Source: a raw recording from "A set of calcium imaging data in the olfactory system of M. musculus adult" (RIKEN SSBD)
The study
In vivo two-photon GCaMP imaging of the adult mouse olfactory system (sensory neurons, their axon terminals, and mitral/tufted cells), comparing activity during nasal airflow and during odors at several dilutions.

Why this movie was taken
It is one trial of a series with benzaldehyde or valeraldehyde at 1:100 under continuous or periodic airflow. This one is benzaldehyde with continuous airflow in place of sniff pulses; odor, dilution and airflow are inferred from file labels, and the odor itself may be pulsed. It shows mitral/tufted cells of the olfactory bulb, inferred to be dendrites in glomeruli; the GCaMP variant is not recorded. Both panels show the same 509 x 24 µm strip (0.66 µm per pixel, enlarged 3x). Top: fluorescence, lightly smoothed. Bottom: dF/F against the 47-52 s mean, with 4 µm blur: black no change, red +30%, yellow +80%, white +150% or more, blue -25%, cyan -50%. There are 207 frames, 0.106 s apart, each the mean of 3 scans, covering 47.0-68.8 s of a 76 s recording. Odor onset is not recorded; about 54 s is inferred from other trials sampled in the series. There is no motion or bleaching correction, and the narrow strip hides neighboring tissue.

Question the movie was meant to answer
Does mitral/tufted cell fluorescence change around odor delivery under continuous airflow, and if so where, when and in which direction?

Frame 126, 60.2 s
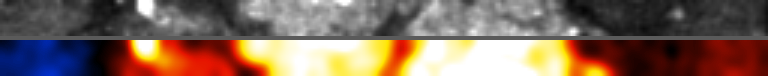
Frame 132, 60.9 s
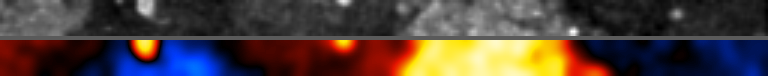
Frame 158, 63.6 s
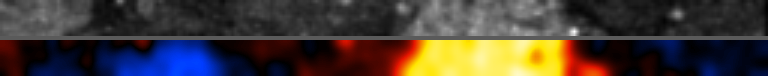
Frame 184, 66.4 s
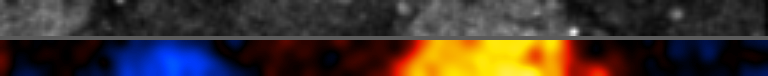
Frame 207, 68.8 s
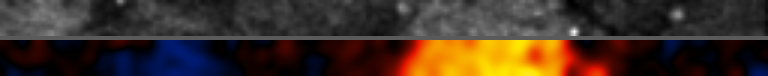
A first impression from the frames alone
One glomerulus stays active for over eight seconds after its equally driven neighbor shuts off. Seen: both mid-strip tufts follow the same ten pulses above 150%. When the beat stops, the nearer tuft falls to about 10% by 60.9 s, while the farther one holds near 110% and glides to 60-65% by 68.8 s with no beat. The neighbor's half-second fall excludes slow indicator decay as the general cause, assuming both express the same indicator. Inference: calcium entry continues in one glomerulus only, through lingering odor on its receptor, slow sensory-axon release, or self-sustaining sister-cell excitation. Its troughs were already rising during the train, so the plateau may be built pulse by pulse. The notes report the same in all three benzaldehyde trials checked, but not with valeraldehyde, so it belongs to an odor-glomerulus pair.

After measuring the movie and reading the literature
One glomerulus keeps glowing after odor pulses end
In one strip of mouse olfactory bulb, two neighboring clusters followed the same benzaldehyde pulses about equally, but when the pulses stopped one went dark within about a second while the other dipped, rose again and stayed lit for over eight seconds, in 3 of 3 benzaldehyde trials and 0 of 3 trials with another odor that drove it only weakly; the cause is untested.

What cannot be tested comes first. These movies hold no sensory-axon signal, odor trace or blank trial, so the cause of the tail is open. All trials show the same strip, probably one animal, so the claim covers one glomerulus.

A glomerulus is a ball of tissue where sensory axons carrying one odorant receptor meet the dendrites of mitral and tufted cells. Two neighboring glomeruli follow ten benzaldehyde pulses with equal mean strength (0.353 and 0.349 gray units above rest). When pulses end, the near one falls with a time constant of 0.20 s. The far one is still at +109% around 61 s and +61% at the end of the movie. This happens in 3 of 3 benzaldehyde trials and 0 of 3 valeraldehyde trials. Valeraldehyde drives this glomerulus weakly, so odor specificity is suggested rather than shown.

The reader described the tuft as holding. It dips, then rises, in all three trials, in every sub-block and in 84-100% of its pixels, against 0-2% of the neighbor's. Dye or calcium decay cannot rise, so calcium entry continues. Frame averaging, smoothing, movement and repeated frames do not explain it. The excerpt stops before the tail ends.

Three measurements limit the reader's account. Two small bright spots elsewhere also outlast the train, for about 2-3 s in two trials, so exclusivity holds only for whole glomeruli. Build-up across pulses is modest. And the tail is mostly, not wholly, tonic: in the single periodic trial it carries a sniff-rate beat of 0.0133, above the 0.0037 noise level but about 5% of the tail.

That beat, and a tail that decays under continuous flow (two trials) but barely under periodic flow (one trial), lean toward continuing input from the nose: odor held in mucus or on the receptor, or trace odor reaching a very sensitive receptor. I give prolonged sensory input about 60%. Airflow alone also excites sensory neurons, and activity sustained inside the bulb remains possible at about 35%. Release from the suppressed glomerulus G2 is not required, because G2 recovers in 123 while the tail persists.

Such events are known. The nearest paper I opened, PMC8059884, reports prolonged glutamate increases returning slowly after odor offset, specific to glomerulus and odor. Two papers I could not open name persistent mitral discharge and an odor afterimage in their titles. The probable source paper was unavailable and may plot these traces. What may be new is the matched pair with opposite offsets and the dip and rise; the flow dependence rests on one periodic trial.

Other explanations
1. Slow indicator or expression artefact in G4. Against: rapid falls within the train, and rise after it. The return after valeraldehyde is weaker evidence because that response is small. About 2%.

2. Motion, focus or display artefact. Against: stable spot, flat G3, gray panel agrees, three trials. About 1%.

3. Odor still arriving in the air (valve leak or tubing). For: the weak sniff beat in 123. Against: equally driven G3 stops with tau 0.17-0.20 s in all three trials, and the beat is small. Still possible if G4's receptor is much more sensitive and nearly saturated by trace odor. About 25%, inside prolonged sensory input.

4. Odor held in mucus, slow receptor unbinding, or a metabolite. Fits all measurements, tested by none. About 35%, inside prolonged sensory input.

5. Self-sustaining mitral/tufted or external tufted excitation. Fits the mostly tonic, whole-glomerulus tail. Against: G3, equally active, does not do it in 0 of 3 trials. About 35%.

6. Disinhibition from suppressed G2. G4-G2 r = -0.85 and -0.80 in 120 and 121, but +0.40 in 123, where G2 recovers while G4 stays high. About 2%.

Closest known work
NEAREST OPENED: PMC8059884 (passages read), Moran et al. 2021, glutamate imaging on mitral/tufted dendrites. Same: some glomerulus-odor pairs show 'prolonged increases that returned slowly to baseline after odorant offset' while others return rapidly; patterns differ between glomeruli for one odor and between odors for one glomerulus; many signals are tonic during odor. Differs, leaving as new: calcium output in an equally driven neighboring pair with opposite offsets, the dip and rise after the last pulse, and a possible dependence on airflow mode (2 trials against 1). I saw none of these in the passages read, which are not the whole paper.

PMC3761593, Patterson, Lagier and Carleton 2013: not open. By title, odor representations 'persist as an odor afterimage'. Likely the direct precedent.

Matsumoto et al. 2009, 'Odor-induced persistent discharge of mitral cells in the mouse olfactory bulb': seen only as a citation.

PMC6597857 (passages read): some mitral responses outlast any sensory input, source unclear. Differs: within an inhalation, not seconds.

PMC7073388 (passages read): similar decay times in same-receptor glomerular pairs. Differs: no seconds-long tail in the passages read.

PMC8578712 (passages read): tonic signals under receptor blockers. Differs: pharmacology, not post-odor persistence.

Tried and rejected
- Slow indicator: rejected by fast falls and post-train rise.
- Motion and duplicated frames: rejected.
- Averaging or projection: regional averaging could not create it, since single pixels and six sub-blocks show it. Each frame is the mean of 3 scans and the panel is smoothed; a 0.1 s average and few-micron blur cannot make an 8 s tail or a rise lasting several frames, but they hide single dendrites. A time excerpt ends at 68.8 s of 76 s, so the tail's end is unseen. The strip is one optical section; activity above or below is hidden.
- Only part of the glomerulus persists: rejected, tail/train CV 0.08-0.09.
- My first statement that the tail has almost no sniff locking: corrected. It is weak but above off-frequency noise in 123.
- 'Nothing else persists': rejected by two small bright spots.
- Reciprocity with G2: fails in 123.
- Strong pulse-by-pulse build-up: only modest.
- Literature on nasal metabolism of benzaldehyde: nothing usable. PMC4219419, PMC4585128, PMC5615249: no matching passage. PMC3746852: not open.

